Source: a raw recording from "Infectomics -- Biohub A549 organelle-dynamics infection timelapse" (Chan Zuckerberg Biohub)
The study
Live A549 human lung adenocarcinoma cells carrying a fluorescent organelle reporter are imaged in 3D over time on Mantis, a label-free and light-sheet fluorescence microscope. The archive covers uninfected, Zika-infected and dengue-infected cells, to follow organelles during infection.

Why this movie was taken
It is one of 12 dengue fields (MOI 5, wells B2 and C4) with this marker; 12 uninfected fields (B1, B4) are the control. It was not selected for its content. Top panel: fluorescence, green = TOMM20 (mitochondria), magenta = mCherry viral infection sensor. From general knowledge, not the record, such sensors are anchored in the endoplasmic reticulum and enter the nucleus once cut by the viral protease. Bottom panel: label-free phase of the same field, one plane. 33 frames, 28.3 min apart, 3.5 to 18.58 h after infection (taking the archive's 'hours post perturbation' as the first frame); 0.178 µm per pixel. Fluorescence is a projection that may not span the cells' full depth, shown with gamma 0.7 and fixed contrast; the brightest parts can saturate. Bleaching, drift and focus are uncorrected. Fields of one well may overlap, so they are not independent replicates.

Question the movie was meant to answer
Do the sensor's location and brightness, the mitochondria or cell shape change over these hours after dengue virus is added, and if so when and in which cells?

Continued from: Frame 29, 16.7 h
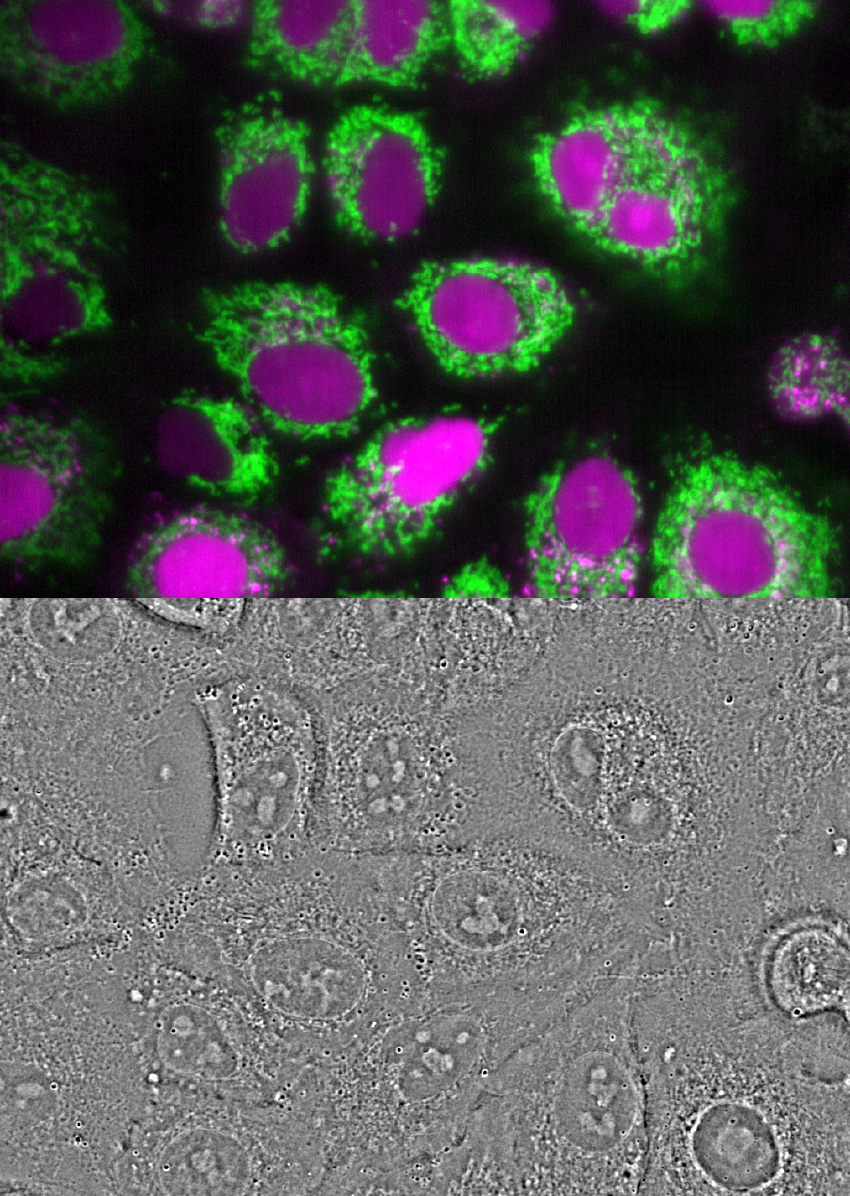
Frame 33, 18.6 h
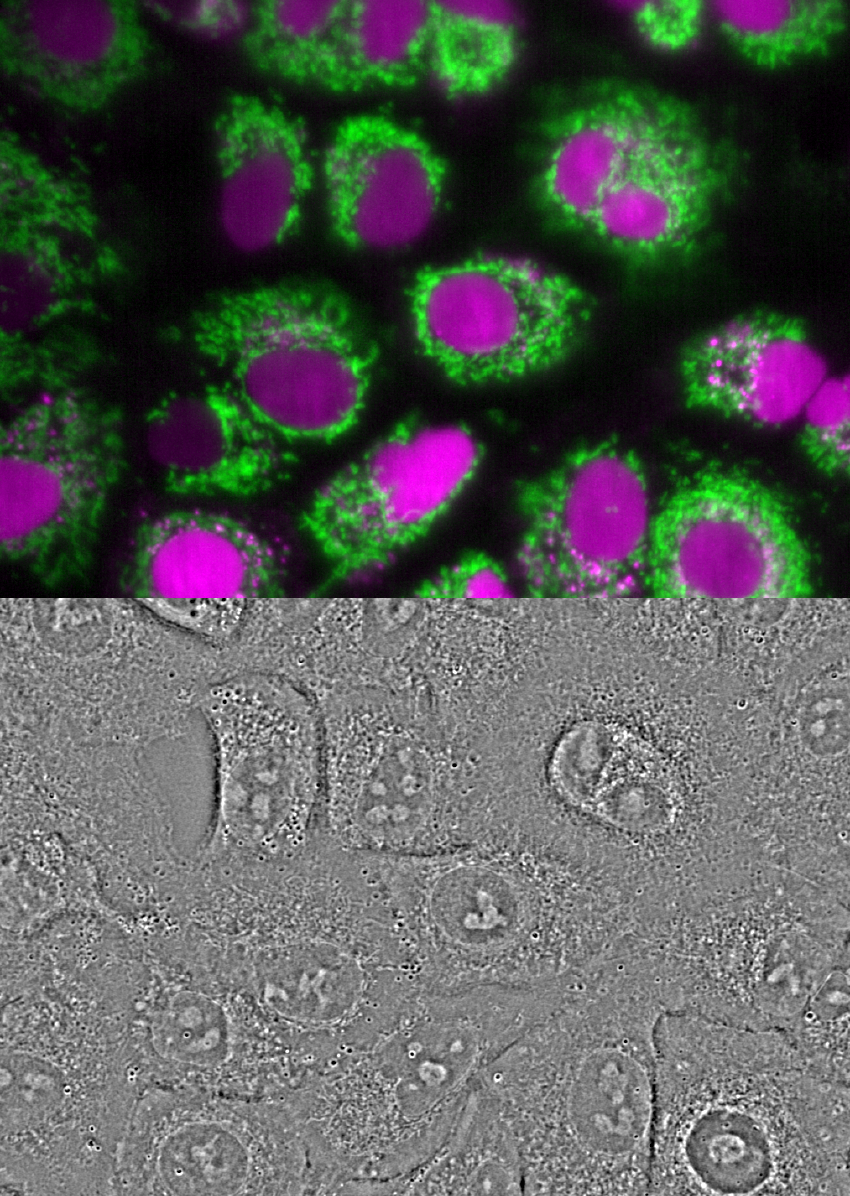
The rounded cell at the right edge completes division, ruling out early death. By 17.2 h one daughter has re-spread, with sensor already concentrated in its re-formed nucleus and mitochondria gathered to one side. By 18.1 h the second daughter's bright nucleus is visible beside it. The mother's nucleus was bright, so both daughters probably re-imported inherited, already freed mCherry as their envelopes sealed. The low-sensor daughters at lower left remain dim yet clearly brighter in the nucleus than outside it, suggesting that refilling scales with the inherited pool, and that a bright new nucleus need not mean fresh NS2B-NS3 cleavage.

The multinucleate cell pulls in and thickens again around intact nuclei, so its flattening was only one phase of reversible shape change.

Elsewhere the shift has levelled off: most nuclei change little after 16.7 h, and every visible nucleus is now brighter than the diffuse sensor around it. Little uncut substrate remaining in the ER could explain the plateau. Mitochondria remain clustered networks, though slight blur at the end limits detail. Over the movie, sensor leaves the ER for the nucleus from about 7-9 h onward without general mitochondrial fragmentation or visible death. Uninfected fields show no such shift through the same hours, so dengue protease is the best-supported cause, although viral protein itself was not imaged.

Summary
Dengue copies its RNA on ER membranes, and its protease, NS2B-NS3, should free the ER-anchored mCherry sensor to enter the nucleus. At 3.5 h most A549 nuclei hold less sensor than their cytoplasm. From about 7-9 h that order reverses. The daughters of an early division lead, and one outshines the middle of the field by 11.0 h. Undivided cells follow, most starting a clear rise between about 8.7 and 12.9 h. In seven undivided cells followed, nuclear sensor ends about 3- to 12-fold above its start, while the diffuse sensor around the nucleus falls to roughly 30-60%. The shift levels off after about 16.7 h, with every visible nucleus brighter than its surroundings. Cells keep migrating, spreading and dividing throughout: the first division is complete at 5.9 h, and others follow near 6.8, 8, 12.9, 15.8 and 17 h. TOMM20-marked mitochondria become short and separate in rounded cells, then form networks again, as expected for fission during mitosis. The sheet nearly closes its lower gap, and no cell visibly dies.

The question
For the sensor, yes. It changes location as well as brightness, in essentially all cells but at different times. The polarised daughter and right-edge nuclei lead, the oval cells follow, then the multinucleate and ring-shaped cells, and the left cell of the upper pair is among the last. The lower-left lineage is dim but switches too. In three uninfected fields nuclei stay darker than their cytoplasm to 18.6 h and do not rise, and four uninfected divisions re-form dark nuclei, so drift, rising expression and mitosis do not explain the shift. A second dengue field from the same well repeats it. Dengue protease is the best-supported cause: a similar reporter enters nuclei from about 8 h of dengue infection and stays out when the protease is inactive (PMC9640912). The comparison rests on one infected and one uninfected well, because the other dengue well lacks the sensor, and no viral protein was imaged.

Mitochondria show no general fragmentation or collapse beyond dividing or moving cells; modest changes could be missed in these dense networks and in the late blur. Shape changes are mostly division, migration and reversible contraction, and uninfected cells divide and move as well.

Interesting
1. Nuclear brightness and sensor cleavage are separable. The lower-left daughters look dim, yet their nuclei hold several times more sensor than their cytoplasm, like the bright right-edge daughters. A nucleus-to-cytoplasm ratio should therefore report infection better than brightness. Confidence is good for the ratio, moderate for infection in this lineage. Test by staining viral NS3 after imaging and comparing both measures.

2. Daughters may inherit freed sensor. In both late lineages sensor disperses when the mother rounds and is back in the new nuclei about half an hour after rounding is seen (12.5-12.9 h and 16.7-17.2 h). A filled new nucleus may therefore report its mother's history rather than fresh cleavage. Confidence is moderate, from two lineages. Test with a protease inhibitor added before mitosis and a cleavage-resistant sensor.

3. The brightest nucleus in mid-field belongs to a daughter whose nucleus was lobed after division. Imperfect segregation or a weak envelope might alter sensor retention, but high expression or early viral replication explains it equally well. Confidence in any link is low. Test by scoring lobing, total sensor and viral RNA in infected and uninfected daughters.

4. The multinucleate cell thickens, flattens and thickens again around intact nuclei (9.2-18.6 h), and its smallest nuclear profile slips from view and returns. Pulsed actomyosin contraction or changing adhesion is possible. The shape change is clear, its cause a guess. Test with myosin and adhesion reporters, and compare uninfected multinucleate cells.

